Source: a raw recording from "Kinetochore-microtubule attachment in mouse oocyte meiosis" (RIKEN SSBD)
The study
The authors examine how attachments between kinetochores and spindle microtubules are regulated during meiosis I in mouse oocytes, including the roles of kinases, phosphatases and the kinetochore protein BubR1.

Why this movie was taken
The set films oocytes expressing mEGFP-BubR1, either wild type or a mutant the archive names 3A. Which one this oocyte had is not recorded, and the meaning of "CAD" in the file name is not explained. Left panel: confocal fluorescence, maximum projection of 17 planes 1.5 µm apart; green is mEGFP-BubR1, magenta is H2B-mCherry (chromosomes). Right panel: transmitted light, middle plane only. 64 frames about 15 min apart, 0 to 943.5 min; 0.068 µm per pixel, field 30 µm. The stage at the first frame is not recorded. Fifteen frames are missing and black. Jumps of the whole field are probably microscope re-centring. Images are smoothed, gamma 0.8, with one fixed contrast per channel, so a weak channel can show mostly background; bleaching is uncorrected. Projection hides depth. The recording was not chosen for what it shows and may be uneventful.

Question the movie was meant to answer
How do the chromosomes behave over time in an oocyte expressing this BubR1 construct, and where, if anywhere, is the mEGFP-BubR1 signal seen?

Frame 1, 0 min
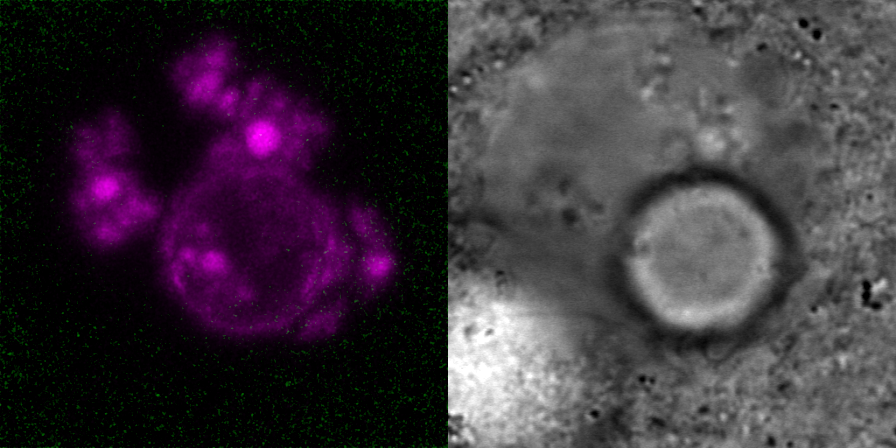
This is a mouse oocyte, in which meiosis I must pair each homologue's kinetochores with microtubules from opposite spindle poles and then separate the homologues into the egg and a small polar body. Fully grown oocytes wait in prophase I inside a large nucleus, the germinal vesicle. When Cdk1 activity rises, the envelope breaks down, the nucleolus disperses, bivalents condense and an acentrosomal spindle assembles over hours. BubR1 is known from other work to load onto kinetochores, support the checkpoint, and recruit the phosphatase PP2A-B56, which opposes Aurora kinases and so stabilises attachments. The experiment asks how chromosomes fare with this BubR1 construct, whose version is unknown here.

The oocyte is still in prophase arrest, or at most on the verge of resuming. A compact nucleolus about 10 µm across sits intact within smooth nucleoplasm set apart from granular cytoplasm. H2B-mCherry shows chromatin wrapping the nucleolus as a thin shell, with looser clumps nearby; their brightest spots are probably chromocentres, where pericentromeric heterochromatin clusters. No separate bivalents have formed. mEGFP-BubR1 is barely expressed: its signal is faint speckle, already slightly denser away from the chromatin than over it, with no kinetochore foci. That fits a prophase nucleus that excludes the protein and whose kinetochores have not yet recruited it, but such low expression could hide weak loading.

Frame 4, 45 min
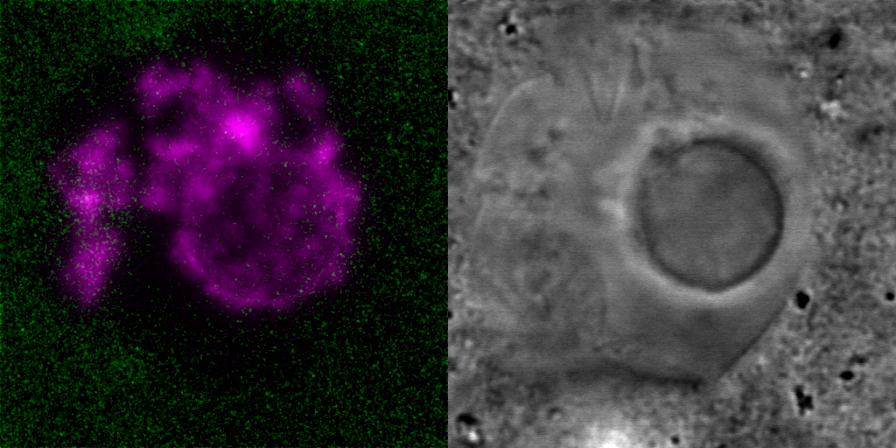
The oocyte appears to be moving toward germinal vesicle breakdown, though it has not completed it. The nuclear envelope, a smooth curve at 15 min, is folded and angular by 45 min. This probably reflects loosening of the lamina as Cdk1 activity rises, although cytoskeletal forces can also wrinkle a germinal vesicle. The nucleolus is still whole; its switch from light to dark interior is a focus effect.

H2B-mCherry shows the chromatin shifting around the nucleolus and its thin shell becoming coarser and lumpier, consistent with early condensation, but no separate bivalents are visible.

mEGFP-BubR1 rises gradually in the cytoplasm, as expected if new protein is being made, while most of the nuclear region stays dark. The nucleus therefore still largely excludes it. One diffuse patch, a few micrometres wide, is an exception: it overlies a chromatin clump beside the nucleolus at both 30 and 45 min and reaches about the cytoplasmic level, so it is more than noise. Cytoplasm may be bulging in at an envelope fold or leaking through it, or chromatin may be starting to recruit the protein, but the patch is too diffuse to call kinetochores.

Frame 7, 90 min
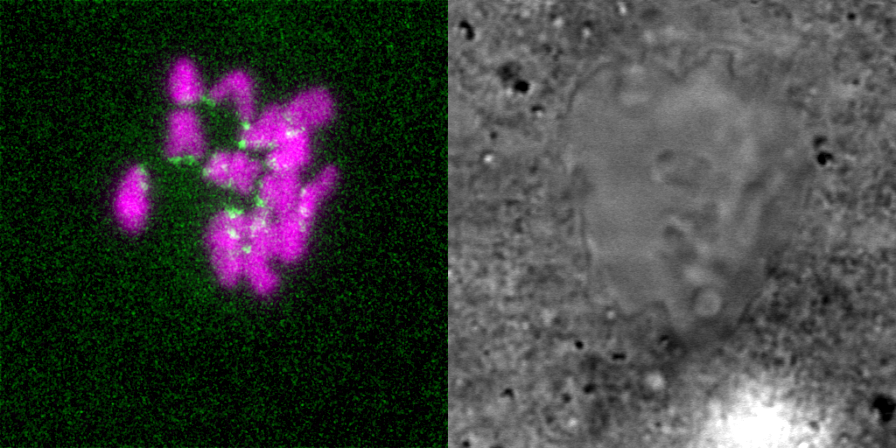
The oocyte has resumed meiosis. Its nuclear envelope lost its barrier between 45 and 60 min: by 60 min the nucleolus is gone and mEGFP-BubR1 has entered the formerly dark nuclear region. A ragged, organelle-poor zone still marks the old nucleus at 90 min.

The chromatin that wrapped the nucleolus collapsed into clumps by 60 min, then resolved by 90 min into short, smooth-edged bodies. These are probably bivalents, compacted by condensin under Cdk1, though many overlap in projection.

mEGFP-BubR1 now loads onto kinetochores. No foci are visible at 60 min, but by 90 min bright spots, some paired, sit at chromosome ends, where mouse centromeres lie. This fits recruitment by the checkpoint scaffold while attachments are absent or immature.

Many foci face the middle of the group, perhaps drawn toward central microtubules, which are unlabelled, or retaining chromocentre clustering. Kinetochore loading alone does not reveal which construct this is.

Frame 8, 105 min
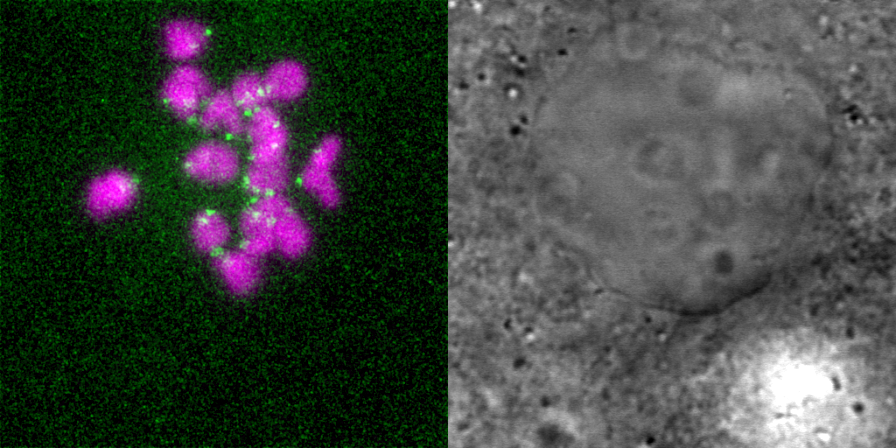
The oocyte is in early prometaphase: its bivalents are still compacting and separating from one another, but they are not aligned. H2B-mCherry shows the elongated and looped bodies of 90 min becoming shorter, rounder masses, although bivalents turned end-on would also look rounder. Continued condensin activity probably drives this. Several remain apart from the main group, so no common plate has formed.

mEGFP-BubR1 stays on kinetochores, now as sharper, more discrete dots. Its persistence fits attachments that are still missing or unstable. Many foci still line the inner faces of the group, and the angular bivalent at one side carries a focus projecting inward ahead of its chromatin, as if microtubules were drawing its kinetochore toward the centre. Other foci sit on outer edges, so the inward bias is incomplete and biorientation cannot be judged.

The ragged organelle-poor zone is broader and rounder, about 20 µm across. Growing microtubules may be pushing organelles outward, but a shifted focal plane could do the same.

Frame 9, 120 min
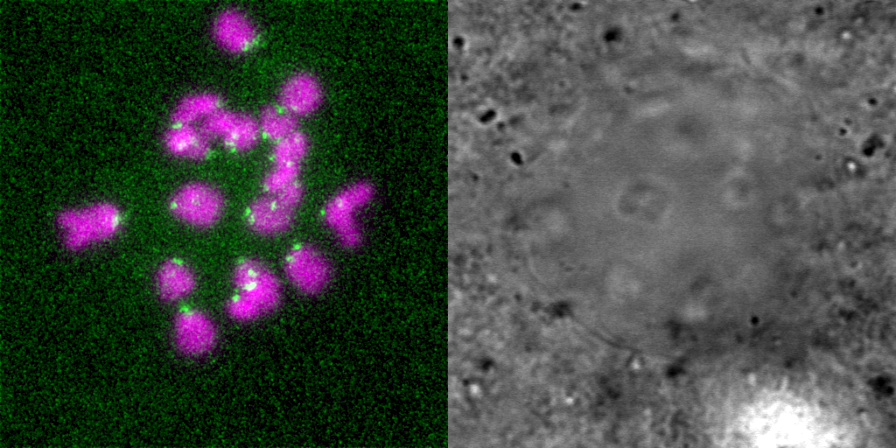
The bivalents are spreading outward from one another, as expected while an acentrosomal microtubule mass grows in their midst. H2B-mCherry shows the group widening by about 4–5 µm in both directions, beyond any shift of the whole field, and the packed lower cluster opening into distinct bodies around emptier cytoplasm. In other mouse oocytes, chromosomes are pushed to the surface of a microtubule ball at this stage, probably by chromokinesins acting on their arms; microtubules are unlabelled here, so this remains inference.

mEGFP-BubR1 remains on kinetochores, and their inward bias is clearer. The outlying bivalents on both flanks, as well as most of the lower ones, carry foci on their central faces with arms trailing outward. This suggests arms pushed away while kinetochores keep lateral contact with microtubules. Homologous kinetochores sharing one side would not be bioriented, although projection can hide a partner. Strong BubR1 retention fits immature attachments, and no plate has formed.

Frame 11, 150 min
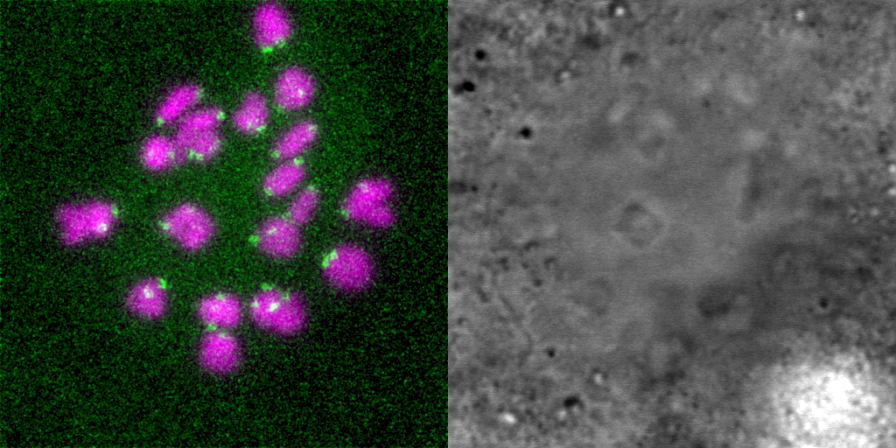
The bivalents have resolved into individuals, and some now appear to be pulled or held from both ends. H2B-mCherry shows the chained masses beside the central space separating by 135 min and the large lower mass parting into two bodies by 150 min. Roughly 18–20 can now be counted, close to the 20 bivalents of a mouse oocyte. The group widens only slightly more, so outward spreading has slowed.

Several bivalents along one flank are oval, lie roughly parallel and carry mEGFP-BubR1 at opposite ends. Homologous kinetochores are probably beginning to engage microtubules on either side, although lateral contacts could also align them and the microtubules are unlabelled. The outermost bivalents still keep visible foci mainly on their inward faces, so the inward bias noted at 120 min holds for them but not for this row.

BubR1 remains on kinetochores in both arrangements, suggesting that attachments are not yet mature. No common plate has formed.

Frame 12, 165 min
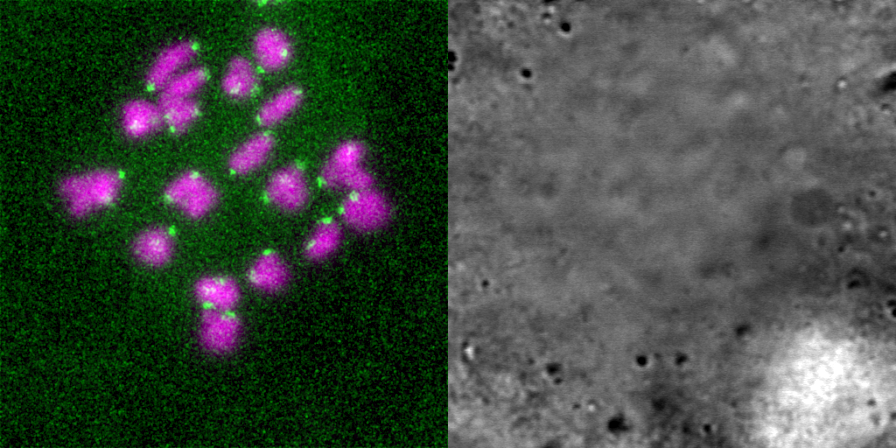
A common spindle axis may be emerging. H2B-mCherry shows several oval bivalents, on both sides of the central space, tilted along nearly the same diagonal, most with mEGFP-BubR1 at opposite ends. Their homologous kinetochores are probably engaging microtubules that run roughly parallel toward opposite poles. The same tilt was already present in part at 150 min, but it now extends beyond the one flank, making chance alignment less likely. Lateral contacts remain possible because microtubules are unlabelled.

Allowing for the drift of the whole group, two members of the earlier row have moved inward, one by about 2 µm, into the formerly emptier centre. The group is no wider, so outward spreading has given way to rearrangement. One bivalent has almost left the field.

The flank and lower bivalents still show mainly inward-facing kinetochores. BubR1 persists even at both ends of oval bivalents, so tip-to-tip orientation has not yet been followed by its loss, and no plate has formed.

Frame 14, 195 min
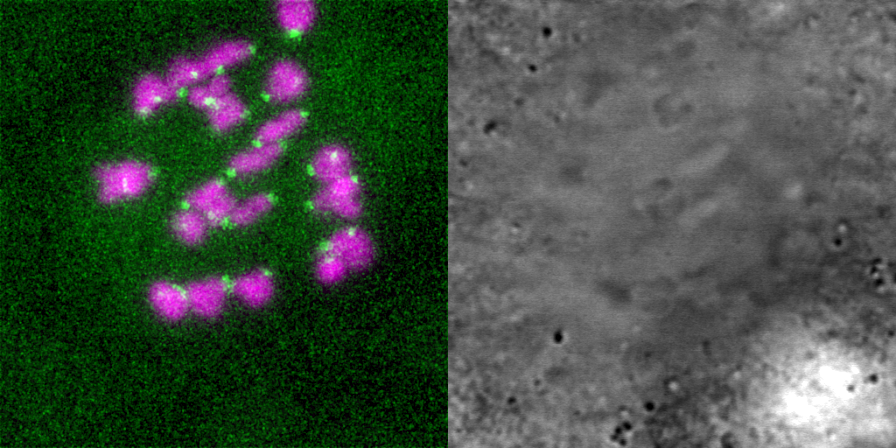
The spreading phase has reversed: the bivalents are being gathered in, and some now seem to be under tension from both ends. Between the left and right outermost bivalents, the H2B-mCherry group narrows by about 3 µm, and its lower edge draws inward, although rotation of the group could shorten its projection.

Three central bivalents are slim rods on nearly the same diagonal, each with mEGFP-BubR1 at both tips. Two of them were already rods at 165 min; they are now narrower, with their tip foci roughly 10% farther apart. Opposing pulls on homologous kinetochores probably stretch them, though tilting into the imaging plane could contribute. This strengthens the case for a common spindle axis.

These rods remain staggered along that axis rather than side by side, so no plate has formed. Flank and lower bivalents still have mainly inward-facing foci. BubR1 stays bright even on the rods, suggesting that any stretching has not yet stripped it from kinetochores.

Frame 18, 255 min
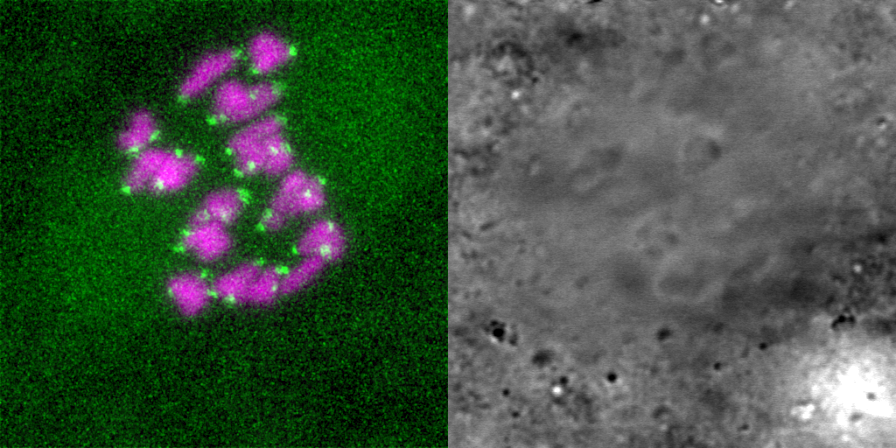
The bivalents have been gathered in, and a bipolar spindle is now taking shape around them. H2B-mCherry shows the group narrowing by a further 3 µm, almost all of it by 210 min, after which its width holds near 15–16 µm; rotation could contribute.

More bivalents carry mEGFP-BubR1 at opposite ends along the established diagonal. The diffuse part of the BubR1 signal, enriched in the organelle-poor region, also lengthens along that diagonal: a zone about 24 by 14 µm at 195 min becomes two lobes flanking the chromosomes, together spanning about 30 µm. Soluble protein probably collects where the spindle excludes organelles, so this supports the spindle axis independently of the chromosomes. In the left outer cluster, where inward-facing foci had dominated, a focus now also sits on its far side. Overlap hides which chromosome owns it, but the inward bias is weakening, as expected if sister-kinetochore pairs of each homologue capture opposite poles.

The central rods of 195 min do not settle as a plate. By 255 min, bivalents surround a partly open centre. In other mouse oocytes, bipolar sorting of the spindle moves chromosomes to a belt around the future equator (PMC12457643); this may be that belt seen obliquely.

BubR1 remains bright on kinetochores, including those of apparently stretched bivalents, so attachments are probably still maturing.

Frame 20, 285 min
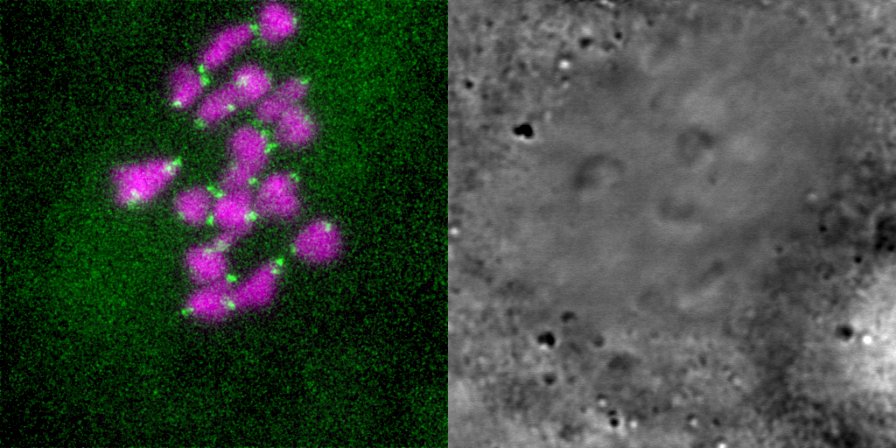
The bivalents are reorganising inside what is probably a bipolar spindle, but without the inward progress seen earlier. The H2B-mCherry group stays about 15 µm wide, held open by an outlier on each flank, and lengthens steadily by about 2 µm. Several bivalents meanwhile move into the formerly open centre, so the belt-like ring gives way to a loose, staggered column. Movement across the spindle could produce this, although rotation could too.

The left outer cluster breaks up by 270 min, when one bivalent shifts toward the upper group. What remains is teardrop-shaped at 285 min, its mEGFP-BubR1-bearing tip pointing inward and another focus at its far side, as if microtubules pulled one kinetochore harder than the other.

Two signs support a spindle on the rods' diagonal: diffuse BubR1 forms elongated lobes on either side of the chromosomes, and faint streaks in the organelle-poor zone, clearest at 270 min, continue beyond the bivalents. The column is not perpendicular to this axis, so this is not a metaphase plate. BubR1 persists on many kinetochores, consistent with unfinished attachment.

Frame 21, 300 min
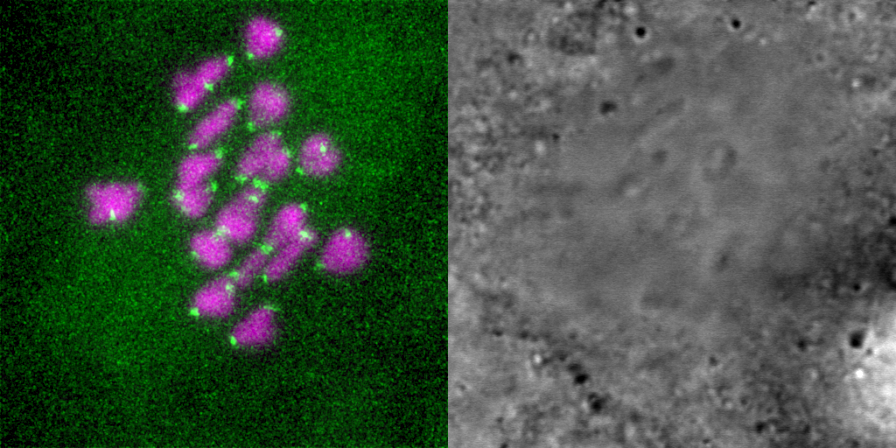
More bivalents are now held along the shared axis, while the two flank outliers lose ground, so alignment is improving without congression. H2B-mCherry shows the crowded central clump opening into separate ovals and slim rods, nearly all tilted along the earlier diagonal. The clearest rod carries mEGFP-BubR1 at tips about 4.5 µm apart, as expected if its homologous kinetochores are pulled toward opposite poles. The diffuse BubR1 zone still extends past the chromosomes on both sides along this axis, as a bipolar spindle region would.

The outliers move apart, widening the group from about 15 to 19 µm, though rotation could add to this. The left one also loses its drawn-out inward tip and becomes blunter. Its inward kinetochore has probably lost pulling force, perhaps through detachment, although a tilt could hide the tip. Aurora kinases destabilise such attachments in other work, but nothing here identifies the cause.

BubR1 remains bright even on the rods, and the bivalents stay staggered, with no metaphase plate.

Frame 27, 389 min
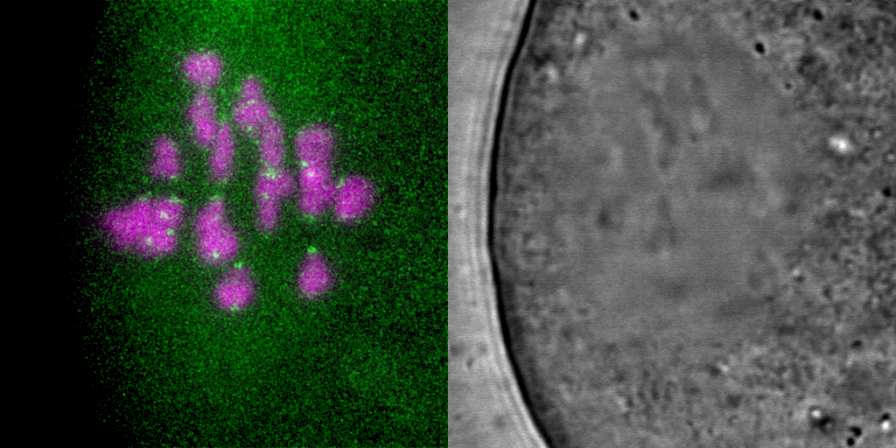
The spindle swings alongside the cortex and kinetochores begin to shed BubR1, as expected when microtubule attachments mature, yet the bivalents still do not congress. The brightest mEGFP-BubR1 foci lose about a third of their contrast between 314 and 389 min, while H2B-mCherry falls by only 7% and cytoplasmic signal holds, so bleaching alone is an unlikely cause, although depth or blur may contribute. About 30 foci can still be told from noise, little fewer than before, so the loss is partial: most kinetochores dim rather than empty. Some stay distinct, including those on the lower outliers' inward ends.

The rods turn together by about 45°, mostly before 359 min, and now lie nearly parallel to the nearby cortex. The elongated zone of diffuse BubR1 turns with them, so the spindle probably rotated, unless the whole oocyte rolled. The group also appears a few micrometres closer to that cortex, perhaps early migration.

H2B-mCherry shows rods stacked in columns spread over about 17 µm along this axis, so there is no metaphase plate. Other bivalents gather beside the left outlier rather than drawing it inward.

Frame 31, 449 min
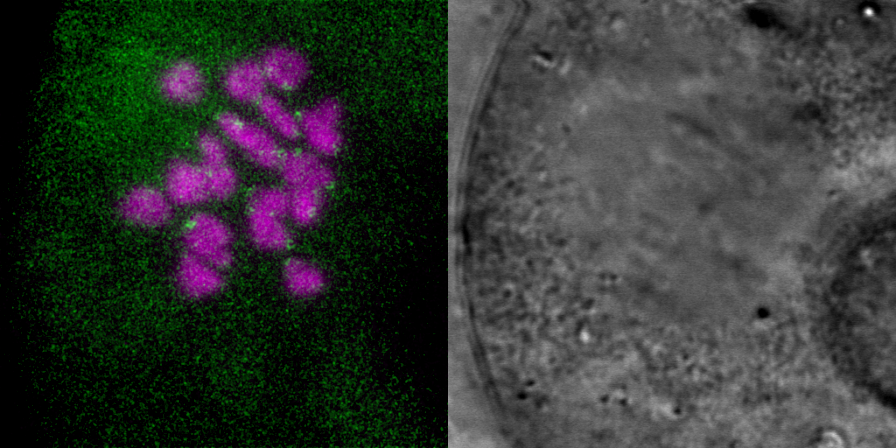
The bivalents remain in prometaphase, reshuffling without forming a plate or separating their homologues. H2B-mCherry shows the left outer cluster loosening by 404 min and, by 434 min, reduced to a lone rounded bivalent at that edge. The group narrows from about 18 to 15 µm but nearly keeps its length, so the partners that gathered there were probably drawn back inward.

Between 404 and 434 min the rods turn again by roughly 45°, ending oblique to the nearby cortex. Fewer are now clearly rod-like. The spindle may have rotated and some attachments slackened, but the altered transmitted-light view suggests that the oocyte itself rolled, which could also turn rods end-on.

mEGFP-BubR1 foci stay faint, with some 20 still above noise, at rod ends and on the lower bivalents, so not all kinetochores have lost it. Cytoplasmic signal now also falls, most of all on the side where a large refractile droplet has moved in, and only one flank of the spindle region stays bright. The droplet probably shades the chromosomes, so further kinetochore loss cannot be judged.

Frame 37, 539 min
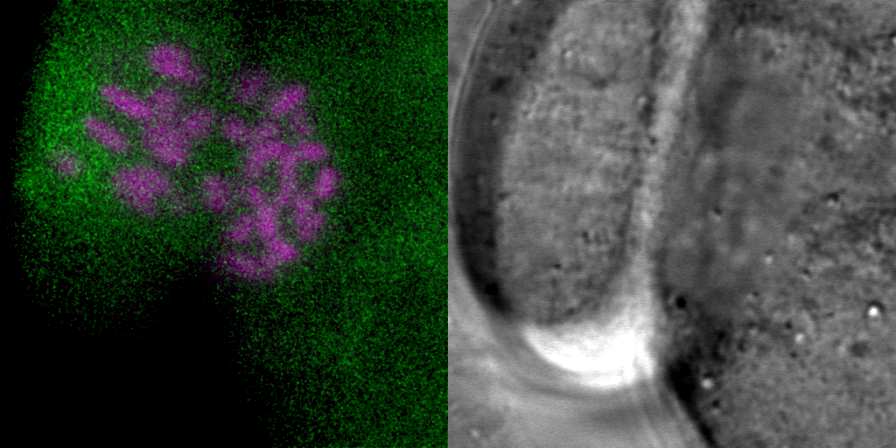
The oocyte finally congresses most of its bivalents, enters anaphase I and forms a polar body. Between 464 and 509 min, the H2B-mCherry group condenses from a scattered field into a loose plate about 6 µm thick, though rotation may help narrow it. By 494–509 min, faint streaks in the organelle-poor zone run roughly perpendicular to the plate, marking the spindle axis. One rounded bivalent stays toward a pole and never joins. A few mEGFP-BubR1 foci are still distinct at 509 min, so loss from kinetochores was incomplete just before division; they lie mainly on the outlier's side, but the droplet shades the other side, so that bias may not be real.

By 524 min smaller bodies appear, one far out on the outlier's side and two opposite, probably homologues leading the separation. By 539 min two sets lie roughly 10 µm apart with a deep cleft between them, across the former plate. In other work, APC/C activation frees separase to cleave arm cohesin, and the spindle positions the furrow. Anaphase therefore began despite an unaligned bivalent, consistent with the weak response of the mouse oocyte checkpoint to a few misaligned chromosomes (PMC3898714).

At least one body lags near the cleft, so missegregation is possible, but overlap prevents counting. A few weak foci remain at 524 min; none is clear at 539 min, although the chromosomes are also dimmer.

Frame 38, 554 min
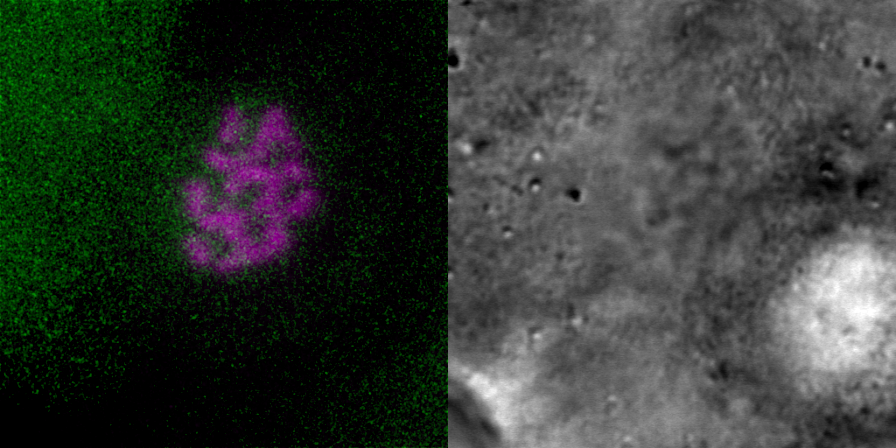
The oocyte has probably passed from anaphase into the transition toward meiosis II, but its orientation or the recorded region changed too abruptly to follow each chromosome set. H2B-mCherry shows one compact group, about 9 by 11 µm, instead of two sets flanking the cleft. Homologues are unlikely to have rejoined: the cleft and neighbouring cell margin have vanished too, so either the oocyte rolled or the field moved. This may be one set seen face-on, with the other outside the imaged volume, or both stacked in projection.

Distinct chromatin bodies remain, with no return to a smooth nucleus. In other mouse oocytes, Cdk1 activity only partly falls after anaphase I, so chromosomes stay condensed for meiosis II. No mEGFP-BubR1 foci are visible, though weak signal around the group limits that reading.

The laggard near the cleft can no longer be identified, so neither accurate segregation nor completed polar-body separation can be confirmed here.

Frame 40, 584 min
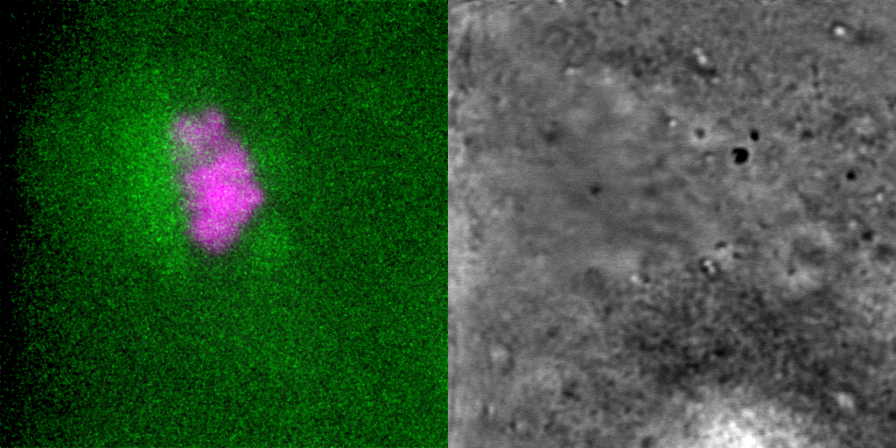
The oocyte is probably passing through interkinesis, the short pause between its two divisions. The H2B-mCherry group, which showed distinct bodies with gaps at 554 min, is now one dense mass about 6 by 10 µm, brightest in its lower part, and individual chromosomes can no longer be separated. In other mouse oocytes, interkinesis begins about 40 min after anaphase onset, lasts about 40 min, and shows diffuse H2B from partly loosened chromatin (PMC6680117); this frame, about 60–75 min after anaphase began, fits that window. No smooth nucleus reforms. A disc seen face-on at 554 min and now edge-on could look similar, so part of the change may be orientation.

mEGFP-BubR1 forms a diffuse cloud on both flanks of the mass, stronger on the side toward the nearby dark margin. This is probably soluble protein collecting in what remains of the first spindle or in the start of the second, rather than kinetochore loading, since no discrete foci are visible.

Both BubR1 and H2B-mCherry signals recover now that the droplet has moved off the chromosomes, so bleaching does not explain their earlier dimming. The second chromosome set and polar body remain out of view, so segregation still cannot be judged.

